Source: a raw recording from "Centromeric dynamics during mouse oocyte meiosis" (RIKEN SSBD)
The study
The collection holds confocal time-lapses of mouse oocytes in meiosis, on SUMO, PIAS ligases, Sgo2 and PP2A at centromeres, and on centromeric cohesion.

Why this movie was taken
It is one of several similar recordings of oocytes expressing either mEGFP-PIAS1 or, as here, mEGFP-PIAS1(dn), the dominant-negative C350S form of this SUMO ligase. It was not chosen for what it shows and may be uneventful. Left panel: fluorescence, a maximum projection of 10 planes 2.7 µm apart; green is the PIAS1(dn) fusion, magenta is H2B-mCherry (chromosomes). Right panel: transmitted light, middle plane only, so the two panels do not cover the same depth. There are 105 frames about 9.46 min apart, from 0 to 983.4 min; 4 are missing and black. The field is 30 µm, at 0.094 µm per pixel. The stage at the first frame is not recorded, and no treatment time is given. Jumps of the whole field are probably the microscope re-centring. Images are smoothed, gamma 0.8, with one fixed contrast per channel, so a weak channel can show mostly background; bleaching is uncorrected. Projection loses depth, and events shorter than the frame interval can be missed.
Question the movie can be used to ask: where is the PIAS1(dn) fusion over time, and what do the chromosomes do in an oocyte expressing it?

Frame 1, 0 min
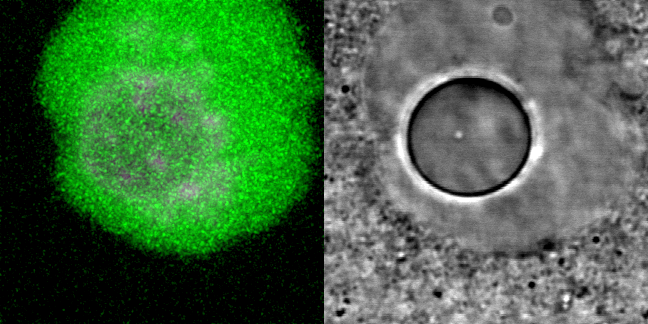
This is a fully grown mouse oocyte still in prophase I arrest, with its large nucleus, the germinal vesicle, intact. PIAS1(dn) fills the nucleoplasm and is nearly absent from the surrounding cytoplasm, so the nuclear envelope is still holding the imported fusion in. In transmitted light the smooth nucleus stands out from the granular cytoplasm and contains one large, round nucleolus, about 11 µm across. PIAS1(dn) is weaker over the nucleolus, suggesting partial exclusion, although the projection mixes in nucleoplasm from other depths. H2B-mCherry is faint, with diffuse patches on and around the nucleolus. That would suit the chromatin arrangement of many full-grown oocytes, which ring the nucleolus, but individual chromosomes are not resolved.

Normally, when meiosis resumes, CDK1 activity rises, the envelope breaks down, bivalents condense and a spindle aligns them. Separase then cuts cohesin along the arms, while Sgo2 and PP2A protect centromeric cohesin so that sister chromatids stay paired until meiosis II. PIAS1 helps attach SUMO to target proteins. The C350S change should disable its ligase activity, probably letting the mutant compete with the endogenous enzyme. The movie can show where this fusion goes once the envelope opens, and whether the chromosomes still condense, align and separate.

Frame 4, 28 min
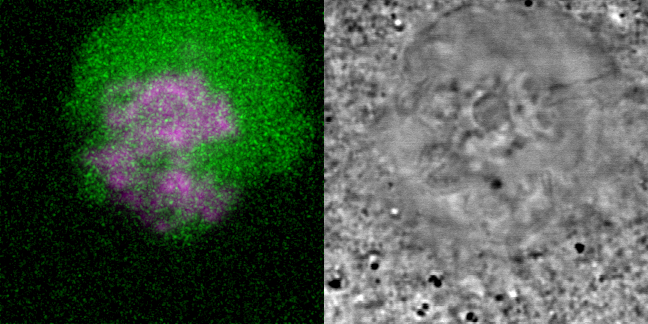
The oocyte has left prophase arrest and is breaking down its germinal vesicle. Through 19 min the nucleolus stayed whole and the nucleus kept its bright load of PIAS1(dn). By 28 min, one frame later, the nucleolus has collapsed into small fragments, including a round remnant about 3 µm wide, and nuclear PIAS1(dn) has dropped sharply. The simplest reading is that the envelope has become leaky and the fusion is diluting into the large cytoplasm, where signal has risen slightly. The remaining nuclear pool and the smooth, creased nuclear area suggest that mixing is incomplete. Degradation could contribute to the drop, but so fast a loss fits leakage better.

H2B-mCherry now marks broad, brighter lobes, some where the nucleolus lay. The chromatin is probably condensing, although the loss of overlapping PIAS1(dn) also makes it easier to see. No individual bivalents or centromeric PIAS1(dn) spots are resolved. CDK1 activation normally drives these changes together, and the dominant-negative fusion has not prevented their onset.

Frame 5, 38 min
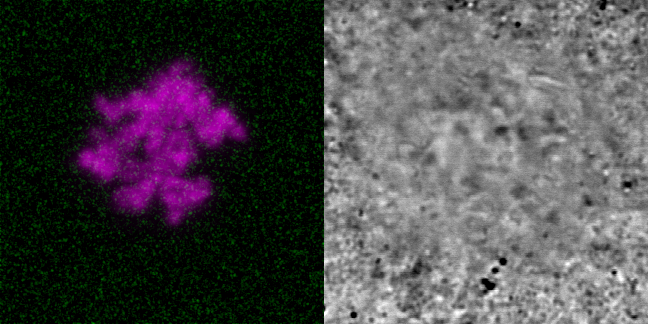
Germinal vesicle breakdown has finished as far as PIAS1(dn) is concerned: the nuclear pool left at 28 min is gone, and the fusion is now a faint, even signal across the field. Loss within about two frames of the intact nucleus supports escape through an opened envelope. A nucleus about 26 µm wide emptying into a typical 75 µm mouse oocyte would dilute its contents roughly 25-fold, close to the 20-fold drop seen here, and the cytoplasm has brightened about fourfold since 19 min. Degradation is possible but not needed. The nucleolar remnant is gone and no continuous nuclear boundary shows in the middle plane, only a short folded line, although a smoother region, still poor in granules, marks where the nucleus was.

The chromatin has condensed into brighter, sharper-edged H2B-mCherry lobes, probably clustered bivalents, with gaps opening between them. The group still spans about 16 µm, so chromosomes are compacting individually more than gathering together. PIAS1(dn) shows no clear enrichment on them, though a small bound pool could lie below the noise.

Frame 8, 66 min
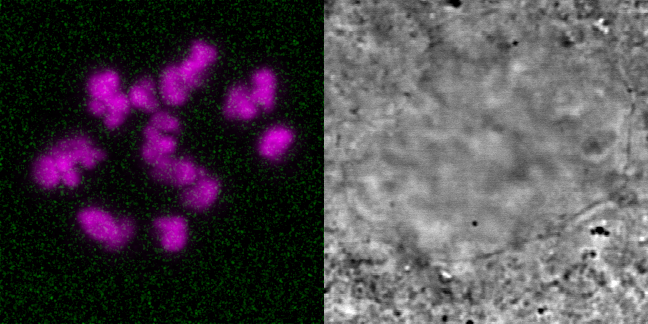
The bivalents are separating from one another and moving outward. At 47 min they still form a joined, lobed mass about 17 µm across. Gaps then widen quickly, and by 66 min roughly ten compact, brighter H2B-mCherry bodies spread over about 24 µm. Mouse oocytes carry 20 bivalents, so several bodies probably hold more than one or overlap in projection. PIAS1(dn) has therefore not blocked condensation or individualization.

In other mouse oocytes, microtubules growing after envelope breakdown first form an apolar ball, and chromosomes travel along its surface [PMC12457643]. That is a likely cause here, though microtubules are unlabelled; no alignment is visible yet.

The granule-poor nuclear territory also persists, with a thin creased border clear by 57 min, probably leftover envelope or excluded membranes. Either way, it no longer retains PIAS1(dn), which stays faint and even without clear enrichment on chromosomes.

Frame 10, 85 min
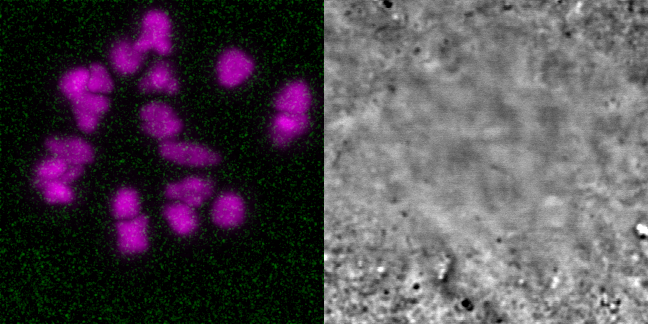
The oocyte is in early prometaphase I, and its bivalents are still individualizing rather than aligning. At 66 min, several near the middle formed one continuous chain. That chain loosens by 76 min and is split by clear gaps at 85 min, leaving roughly 17 or 18 distinguishable H2B-mCherry bodies, close to the expected 20 bivalents. The group widens only slightly, to about 25 µm, so outward spreading has slowed while neighbours resolve. Bodies range from round to rod-like, the longest near 5.5 µm, probably because bivalents differ in shape and are seen at different angles.

Neighbours also shift relative to one another, most clearly in the outlying trio, which suggests chromosomes carried by a growing microtubule mass. No plate or common axis is evident.

The creased border shrinks to a short stretch at 76 min and is absent from the middle plane at 85 min. Envelope remnants may be dispersing, or have left focus; granules remain scarce there. PIAS1(dn) is still near noise, with no convincing centromeric foci.

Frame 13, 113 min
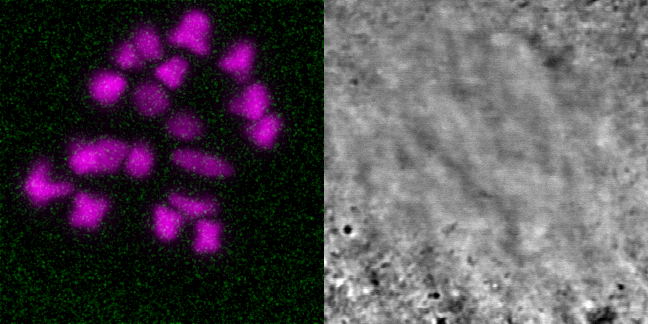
The oocyte remains in prometaphase I: its bivalents keep individualizing and rearranging, while outward spreading has ended. The outlying pair moves outward until the field edge cuts it at 95 min, and the chromosome group still measures nearly 27 µm across at 104 min. By 113 min the pair has drawn back toward its neighbours, and the group measures about 24 µm. Such reversals suggest moving attachments to microtubules, probably still without stable biorientation.

Clusters on the opposite side also break up. I count about 18 H2B-mCherry bodies, at least two of which look composite, so all 20 bivalents may be present. Those near the group's centre are dimmer than most at its rim; they may lie at other depths, as expected if chromosomes sit around a microtubule ball. There is no plate or sign of homolog separation.

Faint parallel streaks cross the granule-poor zone at 113 min. They could be early spindle fibres, but one unlabelled plane cannot distinguish these from membrane folds. PIAS1(dn) remains near noise.

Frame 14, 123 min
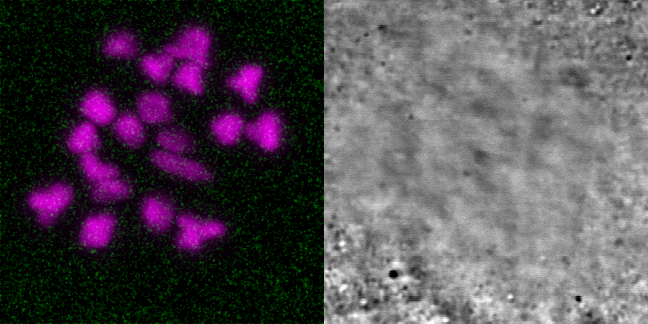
The oocyte is still in prometaphase I, and its bivalents are exchanging neighbours without closing into a plate. The joined chromatin mass on one flank loosens into separate or barely touching bodies, a close pair on the opposite flank separates to leave one bivalent nearer the middle, and two bodies at another edge now touch or overlap. I count about 19 H2B-mCherry bodies, at least one apparently composite, which fits 20 bivalents better than before. The group stays about 24 µm across its widest axis.

Such uneven local moves, beyond a small drift of the whole group, suggest individual microtubule attachments forming and slipping. The central bodies remain dimmer, as a hollow, roughly spherical arrangement would predict. One central bivalent keeps its rod shape, about 6 µm long; tension is possible, but so is a side-on view.

The parallel streaks are no longer evident, so they gain no support as spindle fibres, although focus may have shifted. PIAS1(dn) remains near noise.

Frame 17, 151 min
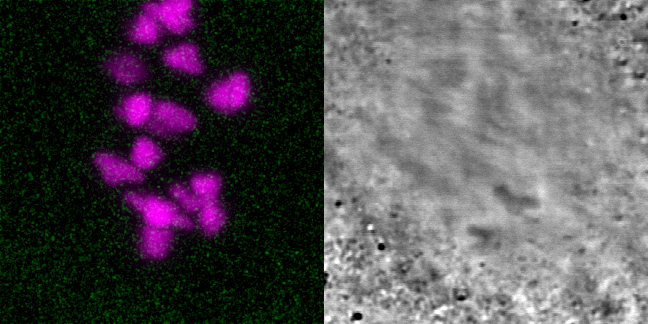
The oocyte has moved further into prometaphase I: its bivalents are gathering from a broad scatter into an elongated band, probably the "prometaphase belt" described in other mouse oocytes, where chromosomes encircle the middle of the forming spindle. The group narrows from about 24 to 16 µm by 142 min while staying about 24 µm long. At 151 min it is about 15 µm wide, with one end cut off by the field edge. A shell of chromosomes turning edge-on could contribute to the narrowing.

Several bivalents are now drawn out obliquely across the band, as expected if microtubules pull toward opposite poles. Faint transmitted-light streaks run roughly the same way, modestly reviving the spindle interpretation. An outlying pair, still off the band at 142 min, lies about 2 µm closer to its nearest neighbour at 151 min, so congression is incomplete.

Two dark rods coincide with H2B-mCherry bodies, so those bivalents probably lie in the middle plane. PIAS1(dn) remains near noise, and its expression has not prevented this gathering.

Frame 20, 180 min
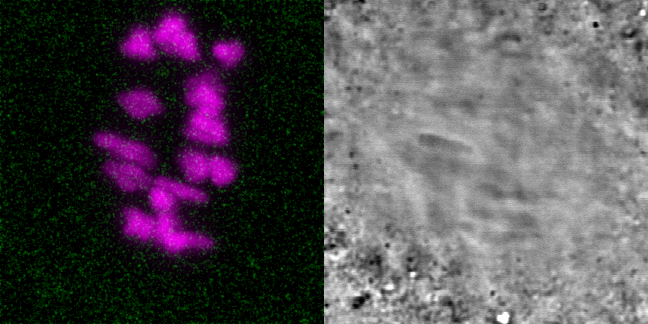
The oocyte is still in prometaphase I, but its bivalents are becoming better organised around what is probably the middle of the forming spindle. At 170 min the main band is about 11 µm wide, yet two bivalents lie off one face, the farther about 4 µm beyond it. By 180 min no chromosome is left out there and two bodies sit side by side at the band's edge. They are probably the same pair drawn back, although nearly 10 minutes between frames leaves identity uncertain. Such excursions and returns suggest attachments still being corrected.

The group now forms an oval loop, about 22 by 14 µm, around a chromosome-poor centre, supporting a prometaphase belt seen obliquely rather than a filled plate. Several rod-shaped bivalents lie nearly parallel across the belt, consistent with tension toward opposite poles.

Dark rods match H2B-mCherry bodies, so some streaks I took as possible spindle fibres may be chromosomes. PIAS1(dn) remains near noise, without convincing foci.

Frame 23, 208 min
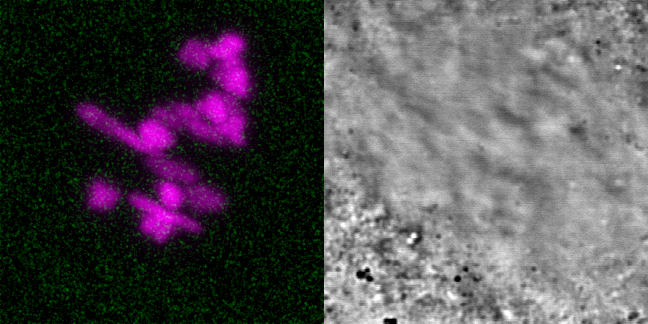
The oocyte is still in prometaphase I: its spindle is probably turning and lengthening while alignment comes and goes. At 189 min the open loop of bivalents has collapsed into a narrow, fuller band, which a belt turning edge-on could also explain. By 208 min it is uneven again. A thin H2B-mCherry rod about 8 µm long projects from one face, and a round body lies off the same face, about 6 µm from the band's middle. Pulling toward one pole could stretch a bivalent this way, though two overlapping end to end would look similar. Neither shows homologs separating.

The rod-shaped bivalents tilt progressively, from about 15–20° to 30–35°, while the band leans to match. Streaks in transmitted light and the granule-poor zone now run along the same slant, strengthening the case for a spindle that excludes organelles, although some streaks are probably chromosomes.

PIAS1(dn) remains near noise, with no convincing centromeric foci.

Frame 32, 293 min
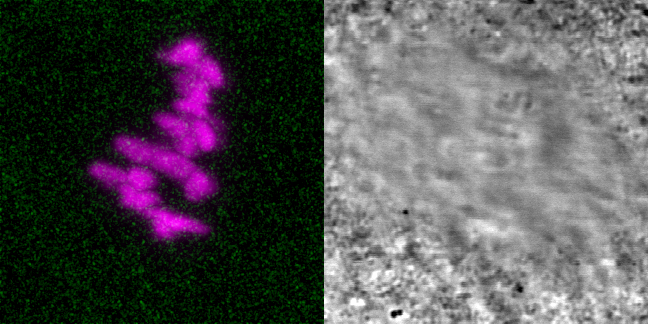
The oocyte is still in prometaphase I, but its bivalents are correcting their positions and settling toward a metaphase plate. The rod and round body that projected toward one pole at 208 min are back against the band by 227 min, when a single bivalent lies off the opposite face, about 6 µm from the band's middle. It is no longer isolated by 236 min, and another body strays to that side at 265 min before the group closes up by 284 min. Repeated returns suggest attachments being released and remade, although identities cannot be followed across these gaps.

By 293 min one half of the band is only about 5–6 µm wide; the other remains about 10 µm, so alignment is incomplete. Rods stay parallel to streaks in the granule-poor zone, supporting a stable spindle axis and probably bipolar tension.

No homologs separate, and PIAS1(dn) remains near noise. About 4.4 hours after envelope breakdown, a lack of anaphase is not unusual for mouse oocytes.

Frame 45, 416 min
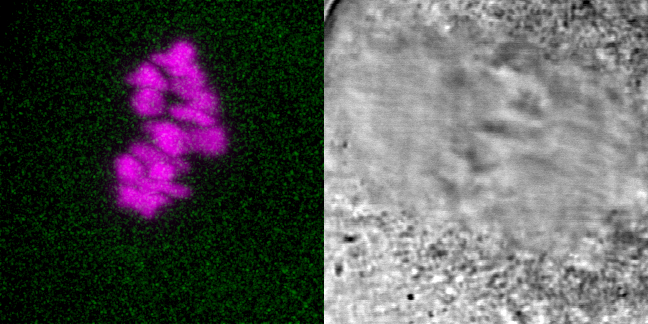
The oocyte is in late prometaphase or approaching metaphase I, and its spindle has probably moved nearer the cortex. A dark curved edge, probably the cell surface, enters the corner beyond one spindle pole by 397 min and is clearer at 416 min, about 12 µm from the nearest chromosome and 18 µm from the middle of the group. The granule-poor zone reaches toward it, as expected for migration along the spindle axis, although re-centring hides the distance travelled. PIAS1(dn)-channel signal falls off on that side, so some of it comes from the cytoplasm. Elsewhere this diffuse signal has crept up by at least a third since 293 min; slow synthesis of new fusion is one possibility, a change in imaged depth another. It forms no clear foci.

Bivalents keep straying and returning: two splay from one end at 312 min, and a cluster bulges from one face at 359 min before rejoining by 378 min. Parallel rods tilt with the streaks, suggesting a rocking bipolar spindle. At 416 min the group is shorter, about 17 µm, with two rounded bodies about 5 µm from the opposite column. This could be an oblique plate or beginning homolog separation, but no continuous gap divides two sets. Six and a half hours after envelope breakdown, this is not an unusual delay.

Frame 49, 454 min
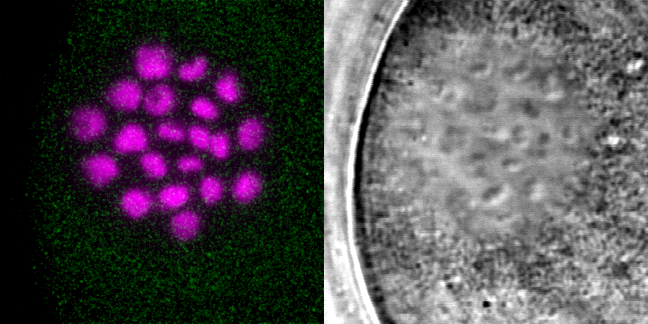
The oocyte has probably reached metaphase I, and its spindle is tipping until we look down it from one pole. The bivalents line up in a band about 10 µm wide at 416 min. Gaps then open gradually, and between 444 and 454 min the group widens from about 13 to 18 µm, becoming a nearly circular, filled rosette. The rods shorten to rounded bodies, and the granule-poor zone also becomes round, as expected for a barrel-shaped spindle seen end-on.

I count 20 H2B-mCherry bodies, matching 20 intact bivalents. This favours the oblique plate over the homolog separation I considered at 416 min, although separated homologs stacked in depth could hide in projection.

The cell surface now lies about 4 µm beside the outermost chromosome. Either the spindle rotated or the whole oocyte rolled. PIAS1(dn)-channel signal drops outside the cell, confirming a weak cytoplasmic component, possibly including autofluorescence. No centromeric foci are evident.

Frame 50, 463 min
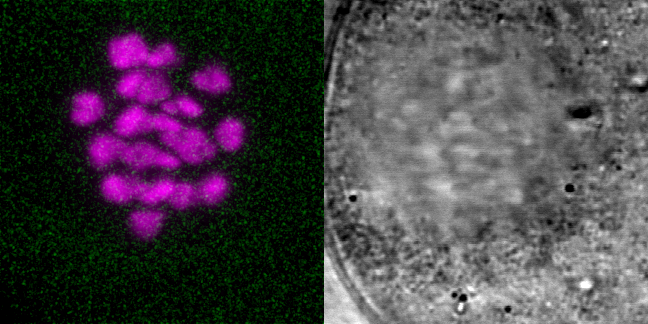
The oocyte's chromosomes are still one group, but the arrangement has changed within one frame, either because the spindle is tipping back from its pole-on view or because homologs have begun to part. The 20 separated H2B-mCherry bodies seen at 454 min now merge into rows: many are drawn out or overlap a dimmer neighbour, mostly in one direction, and the group narrows along that direction from about 18 to 16 µm.

Tilt alone would turn end-on bivalents into side-on rods and overlap those at different depths. Early anaphase I, seen slightly off the pole, could also produce offset pairs. I favour tilt: I still distinguish only about 20 bodies, several rim ones remain single, and no gap divides two sets. The nearest cell surface is now about 6 µm from the chromosomes and looks different, suggesting that the oocyte rolled or shifted in focus. The granule-poor zone stays rounded, so any tilt is partial.

PIAS1(dn) shows no chromosomal enrichment. About 7 hours after envelope breakdown, anaphase would be plausible.

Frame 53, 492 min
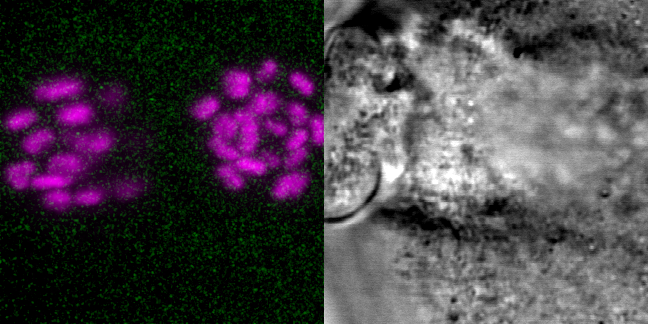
The oocyte has entered anaphase I, and its homologs have separated. At 473 min the chromosomes still form one group, now about 12 µm wide instead of 16, so tilt was the better reading at 463 min. By 482 min many are drawn out along the streaked spindle axis, probably as homologs begin to part. One frame later, H2B-mCherry marks two sets about 18 µm apart. This fits separase cutting arm cohesin after APC/C activation, followed by spindle elongation. PIAS1(dn) expression has not prevented segregation, about 7.7 hours after envelope breakdown.

Beside the outer set, a rounded, membrane-edged lobe bulges from the surface, probably the first polar body forming; closure is not shown. I distinguish about 12 bodies in the outer set and 17 in the inner one, but overlap, depth and the field edge prevent judging equal segregation. Two dim outer bodies could be trailing or lie deeper. Sister cohesion is unresolved, and PIAS1(dn) remains near noise without clear foci.

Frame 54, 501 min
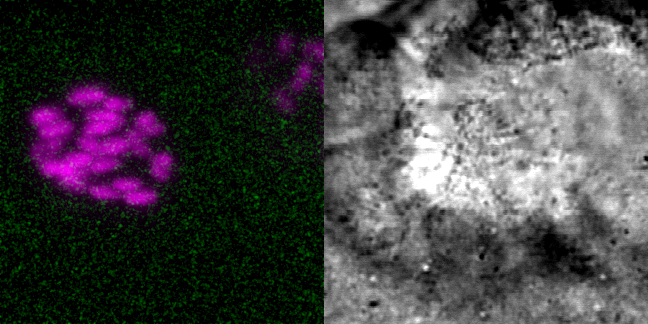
The oocyte is still in anaphase I or has reached telophase I, with its homolog sets still apart and no sign of chromosomes rejoining. The clear set is tighter: its H2B-mCherry bodies, roughly 15 to 17 with many touching, lie in a group about 13 by 11 µm. It is probably the outer set: it has moved only about 3 µm in the field since 492 min, it stays on the side where the surface lobe was, and the diffuse PIAS1(dn)-channel signal is weakest around it, as near the cell's edge. The two dim bodies at its inner edge have then probably caught up or come into better depth range.

The other set, probably the oocyte's own, is now dim and cut by the field edge. It has probably moved deeper or partly out of the imaged stack as the division axis tilted, rather than lost chromatin. The visible parts lie about 20 µm apart, so further spindle elongation is possible but not measurable.

The sharp edge of the surface lobe has left the middle plane, so polar body closure remains unproven. PIAS1(dn) stays faint, with no enrichment on either set.

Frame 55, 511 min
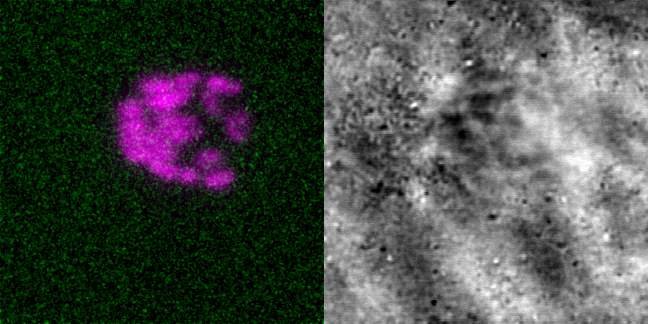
The oocyte is probably in telophase I, with the one homolog set in view packing together. Most of its H2B-mCherry bodies have fused optically into a curved mass, with a few dimmer bodies completing an incomplete ring around a chromosome-poor gap, the whole about 12 by 11 µm. A ring or cup of chromosomes seen obliquely would look like this, and tilt alone could cause much of the merging. The chromatin remains dense, with no sign of a new nucleus; mouse oocytes normally enter meiosis II without one.

The set in view has probably changed. In one frame the surface lobe and any cell edge vanish, granular cytoplasm surrounds the chromosomes, and the diffuse PIAS1(dn)-channel signal rises by more than half across the whole field. That is too sudden for new synthesis but expected if the field re-centred deeper in the cell, on the oocyte's own set, leaving the outer set out of view. The alternative, that the same set shifted about 7 µm in the field, cannot be excluded, so packing of one set over time is not strictly shown. Polar body closure cannot be judged. The raised PIAS1(dn) signal is even, with no enrichment on the chromosomes.

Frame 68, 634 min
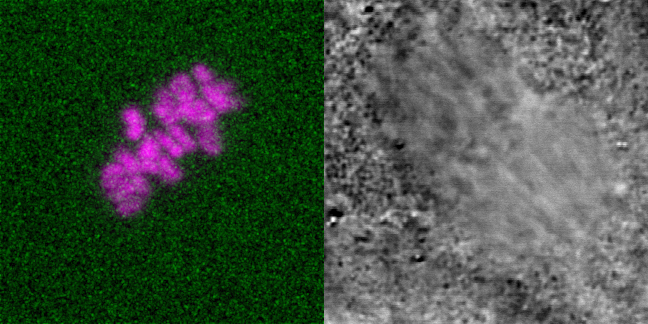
The oocyte has entered meiosis II: the chromosomes reorganise on a new bipolar spindle and are now nearing alignment. The telophase set stays compact, about 11 µm across, at 548 min, then loosens by 558 min into projecting chains and a separate row. By 596 min it is spread as individual bodies. About two hours after anaphase onset, at 615 min, these have gathered into a band about 7 µm wide, which broadens to about 10 µm at 624 min. At 634 min it is about 16 µm long with one body about 4 µm off its midline, so alignment is incomplete.

The streaked, granule-poor spindle zone, over 25 µm long and perpendicular to the band, indicates that this is the oocyte's own set. At 586–596 min a faint H2B-mCherry body appears about 23 µm away, beside a rounded profile with a dark rim; this is probably chromatin of the first polar body, mostly outside the stack. No nucleus re-formed.

At 596 min I distinguish roughly 15–18 bodies, some two-lobed along the streaks and one cut by the field edge. That fits 20 dyads better than 40 separated chromatids, suggesting that centromeric cohesion largely survived meiosis I; centromeres are unlabelled. Diffuse PIAS1(dn) signal has about doubled since 511 min but stays even, without foci. The gradual rise suggests new synthesis, although imaging depth could contribute.

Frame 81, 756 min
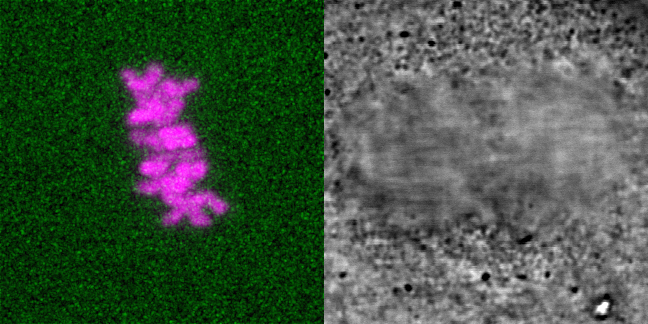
The oocyte is settling into metaphase of meiosis II, with chromosomes still making small corrections on a turning spindle. The body off the plate at 634 min is no longer isolated by 652 min, but others stray about 3–4 µm from opposite faces at 719–738 min before most draw back. By 756 min the plate is locally about 6 µm wide and 16 µm long.

Spindle streaks and plate turn together by about 45–60°, mostly by 719 min, through spindle rotation or rolling of the oocyte.

Many H2B-mCherry bodies are two-lobed along the spindle, and forked arms project at the plate's ends. That suits dyads with sister arms splayed but centromeres joined, although overlap prevents counting. No sister sets separate about 4.4 hours after anaphase I. Unfertilised mouse eggs normally arrest here, held by Emi2 inhibition of APC/C. The diffuse PIAS1(dn) signal keeps rising slowly through the cytoplasm, but it shows no detectable chromosomal enrichment.

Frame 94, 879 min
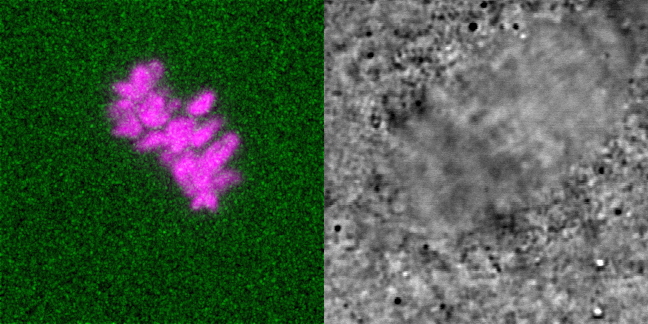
The oocyte holds in metaphase II, but its plate loosens rather than tightening steadily, so "settling" at 756 min was premature. The chromosomes form their narrowest band at 775 min, about 6 µm wide; the group broadens by 794 min, and at 804 min a body about the size of a dyad lies detached beside one end of the plate before touching it again at 813 min. The plate partly closes up by 842 min and splays to about 9 µm by 860 min. At 860 and 879 min one short H2B-mCherry body, about 2.5 µm long, stands off one face, some 4–5 µm from the midline. It could be a dyad whose attachments are being corrected or, given its size, a lone chromatid; overlap prevents deciding.

Plate and granule-poor spindle zone turn together by roughly 25°. Rods lie parallel along the spindle, as tension would predict, and short bodies sit in rows of two or three at 860 min. An obliquely viewed plate could produce that and some of the broadening, so it does not establish loss of sister cohesion. No two sister sets part, about 6.5 hours after anaphase I, consistent with arrest. Diffuse PIAS1(dn) signal is now well above its prometaphase I level, yet still even, with no foci on the chromosomes.

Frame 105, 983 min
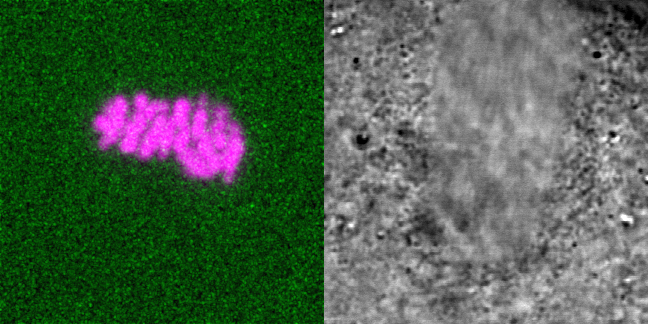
The oocyte still holds in metaphase II at the movie's end, about 8 hours after anaphase I, and its plate has become more orderly again. A short body stands off one face at 879 min, touches the band at 898, stands off at 917, rejoins by 927 and is off again at 946–955 min. If it is the same chromosome, this suggests repeated attachment correction, though tilt could hide the gap and a lone chromatid is not excluded. A second, rod-shaped body projects from the same face near one end at 889–908 min. By 964 min neither is isolated.

Plate and granule-poor spindle zone swing together by about 20° between 946 and 964 min, through spindle rotation or rolling of the oocyte. At 983 min many H2B-mCherry rods lie parallel across a plate 14 µm long and mostly 5.5–7 µm wide, as expected for dyads under bipolar tension. No sister sets part.

Diffuse PIAS1(dn) signal has levelled off, about six times its prometaphase I level, and still shows no detectable chromosomal enrichment. Its expression permitted both alignments and anaphase I, but this single oocyte cannot show how strongly endogenous PIAS1 was inhibited.

